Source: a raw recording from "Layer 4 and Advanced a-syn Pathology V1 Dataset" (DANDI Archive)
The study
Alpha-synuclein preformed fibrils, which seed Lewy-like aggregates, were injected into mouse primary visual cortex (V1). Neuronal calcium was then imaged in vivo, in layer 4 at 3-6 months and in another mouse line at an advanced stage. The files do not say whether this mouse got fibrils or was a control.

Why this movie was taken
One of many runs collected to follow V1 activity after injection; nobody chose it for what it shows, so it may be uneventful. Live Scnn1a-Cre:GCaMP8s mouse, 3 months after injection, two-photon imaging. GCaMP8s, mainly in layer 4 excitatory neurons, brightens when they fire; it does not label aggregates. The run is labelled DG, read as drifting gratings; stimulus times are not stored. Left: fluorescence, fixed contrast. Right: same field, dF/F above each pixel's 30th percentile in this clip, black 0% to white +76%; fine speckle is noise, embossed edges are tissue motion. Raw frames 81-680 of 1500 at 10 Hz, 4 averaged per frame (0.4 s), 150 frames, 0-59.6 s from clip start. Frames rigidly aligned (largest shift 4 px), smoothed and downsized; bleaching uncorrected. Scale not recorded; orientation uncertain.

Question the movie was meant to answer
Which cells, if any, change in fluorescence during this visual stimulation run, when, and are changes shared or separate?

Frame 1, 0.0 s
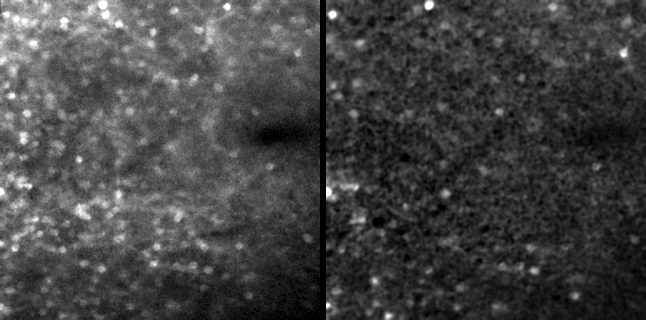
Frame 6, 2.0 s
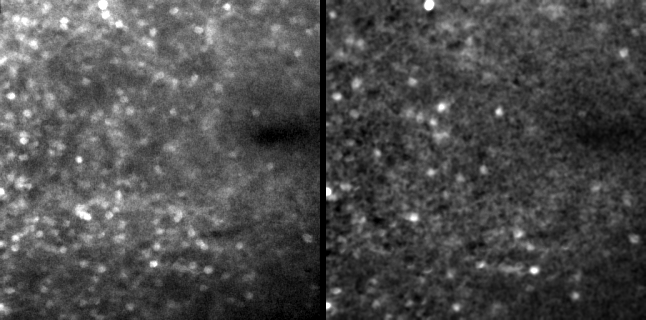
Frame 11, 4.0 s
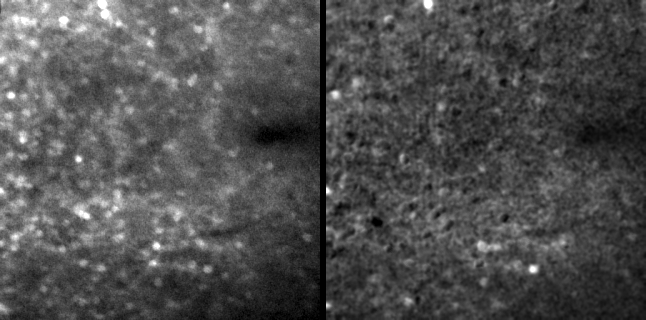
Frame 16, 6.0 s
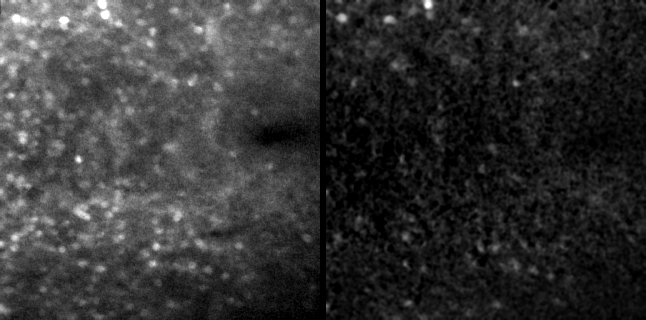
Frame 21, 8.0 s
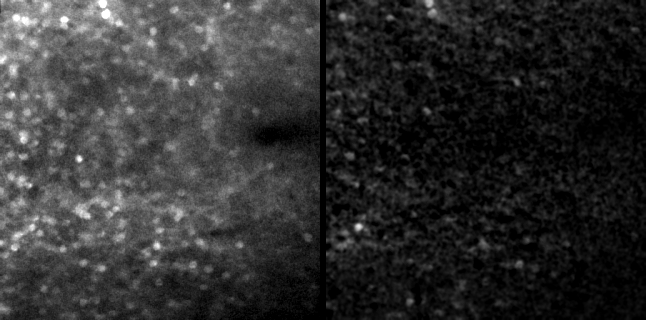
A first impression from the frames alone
A neuron that is dark during some population rises and switches on in a lull. Frames: a soma-sized dark spot at this neuron's position persists from 0 to 4.8 s, while the field is at its most active, and is seen again at 34.0 s as the neuropil rises. The same position becomes the only strongly bright soma at 37.2 s, when almost everything else is dark. It is also strong at 24.4-25.2 s and 49.2 s; the strong episodes start about 12 s apart, and two of them sit at or next to shared lows. Inference: it may be suppressed by the stimulus, prefer stimulus offset or blanks, or receive inhibition when the population is driven. Caveats: the 30th-percentile baseline is raised in a frequently active cell, so a dark spot may mean only silence against its own elevated reference; and it also fires through raised neuropil at 24.4 and 38.4-40.8 s, so the opposition is partial.

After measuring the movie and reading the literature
A neuron firing out of step with neighbours
One very active cell in mouse visual cortex fires largely on its own schedule, and its dark spots while the field is bright mostly mean that it is silent against a field-wide glow; there is no good evidence that it is being switched off.

The tests that would settle stimulus preference, alignment to grating times and all 1500 frames, cannot be run. What follows rests on one cell over 150 frames.

Most of this layer 4 field brightens and dims together. The question is whether one lower-left neuron does the opposite.

The picture is real. The soma is dark in the dF/F panel from 0 to about 4.4 s and near 34 s while its surroundings are bright. At 36.8-37.6 s it is the only strongly lit soma of 259, at dF/F 0.50 against 0.12 for the next. Tissue motion does not explain this.

The opposition is not supported. Raw soma fluorescence correlates positively with the field: 0.16, or 0.37 detrended. Subtracting the surrounding ring brings these to -0.03 and 0.19, no different from shifted controls. When the cell's transients were shifted in time and added to 14 quiet somata, 36% of the results had a raw correlation as low. Simple independence is enough. Between 0-4 s and 5.6-13.2 s its raw fluorescence did not change (ratio 1.002), while the ring was 16% brighter in the first period. The dark spot shows a cell that stayed silent while the field brightened, against a baseline that its own activity, in 40% of frames, had raised. The 60 s excerpt and percentile baseline therefore help to make it.

The look is not special to this neuron. A test that finds it as 1 of 255 somata here finds 26 of 1333 in five other movies, in every one, with most (9 of 271) in a spontaneous run. Neither gratings nor this mouse are needed.

Three measurements go the other way. It has the lowest raw population correlation of 259 somata. Its floor follows its ring least (slope 0.47, reached by 1.4% of grafts, though by 11-42% of shifts of its own trace). And 5 of its 10 onsets, including 24.4 and 36.4 s, fall in a part of the field's ~4 s rhythm that holds only 19 of 124 onsets of other cells (P=0.017). That would suit an offset- or blank-preferring cell, but the window was chosen after looking, the other five onsets rise with the population, and at a stricter threshold only three remain. That the rhythm is the stimulus cycle is inference.

The most economical reading is a selectively tuned or weakly coupled 'soloist', as described in mouse V1 (PMC6557841) and macaque V1 (PMC13171287). Cause, tuning and inhibition are untested. The record contains no analysis and searches found no source paper. Nothing bears on alpha-synuclein, because treatment is unknown.

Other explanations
(1) Offset- or blank-preferring cell, about 12%. For: the field has a 3.93-4.0 s rhythm; 85 of 124 onsets of other cells fall at phase 0.4-0.8 and only 19 of 124 at 0.1-0.4, where 5 of 10 target onsets fall, including 24.4, 36.4 and 48.8 s; Fisher P=0.017. Against: the other 5 of 10 rise with the population; the phase window was chosen after seeing the data; at a stricter threshold 3 onsets remain, 1 of them in phase; grating times are not stored, so the needed test cannot be run. (2) Suppression below tonic firing during population drive, about 5%. For: ring slope 0.47, lowest of 259 somata (5th percentile 0.83), and 1.4% of grafts; ring-subtracted F is lowest at 0-4 s (147) and 32-36 s (156) against 167-174 in other quiet spells. Against: the gap is 10-20 units (3-7% of soma F) at coefficient 0.5, where the cell's own shifts give such a slope in 42%; the lowest lagged correlation (-0.34 at 2.8 s) is reached by 23% of shifts. (3) Motion or focus, about 2%: shifts and similarity argue against it. (4) Alpha-synuclein-related activity, about 1%: untestable, since treatment is unknown and aggregates are not labelled.

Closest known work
Nearest opened: PMC6557841 (passages read): two-photon calcium imaging in mouse V1; pyramidal neurons range continuously from weakly coupled soloists to choristers, and some active cells are network-uncoupled. Same: an active cell weakly tied to its neighbours. Differs: layer 2/3, spontaneous activity. What is left as new: nothing beyond an example in a layer 4 targeted line during a run labelled gratings. PMC13171287 (passages read): the same spectrum in macaque V1/V4, similar in spontaneous and driven activity, soloists less aligned with ON-OFF population states; species and method differ. PMC7092962 (passages read): mouse V1 gratings down to layer 4, measured neuropil contamination 0.35-0.72; supports the background reading, does not describe this cell. PMC10823231 (searched for 'suppressed' and 'offset', no match). PMC8643497 (passages read): fibril-seeded mice, S1, whisking-linked correlations raised; no such cell in those passages. PMC4449271 (Okun 2015) and PMC3040721 (remembered as reporting suppressed V1 cells): not in the open collection, so only leads.

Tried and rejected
Could not be run: alignment to grating onset and offset, the full 1500 frames, and following the cell in the same mouse's other runs (different fields). Light leak as the source of the 4 s rhythm: modulation scales with local brightness (r 0.97) and is weak in the vessel (slope 0.15), so it is not uniform added light. A 12 s repeat: autocorrelation 0.32 at 11.6 s, but about five cycles fit and the three strong onsets suffice to make it. Lagged opposition: -0.34 at 2.8 s, not significant (23% of shifts). First threshold test across movies was insensitive, replaced in a check. First envelope script failed on a missing library, redone in a check.

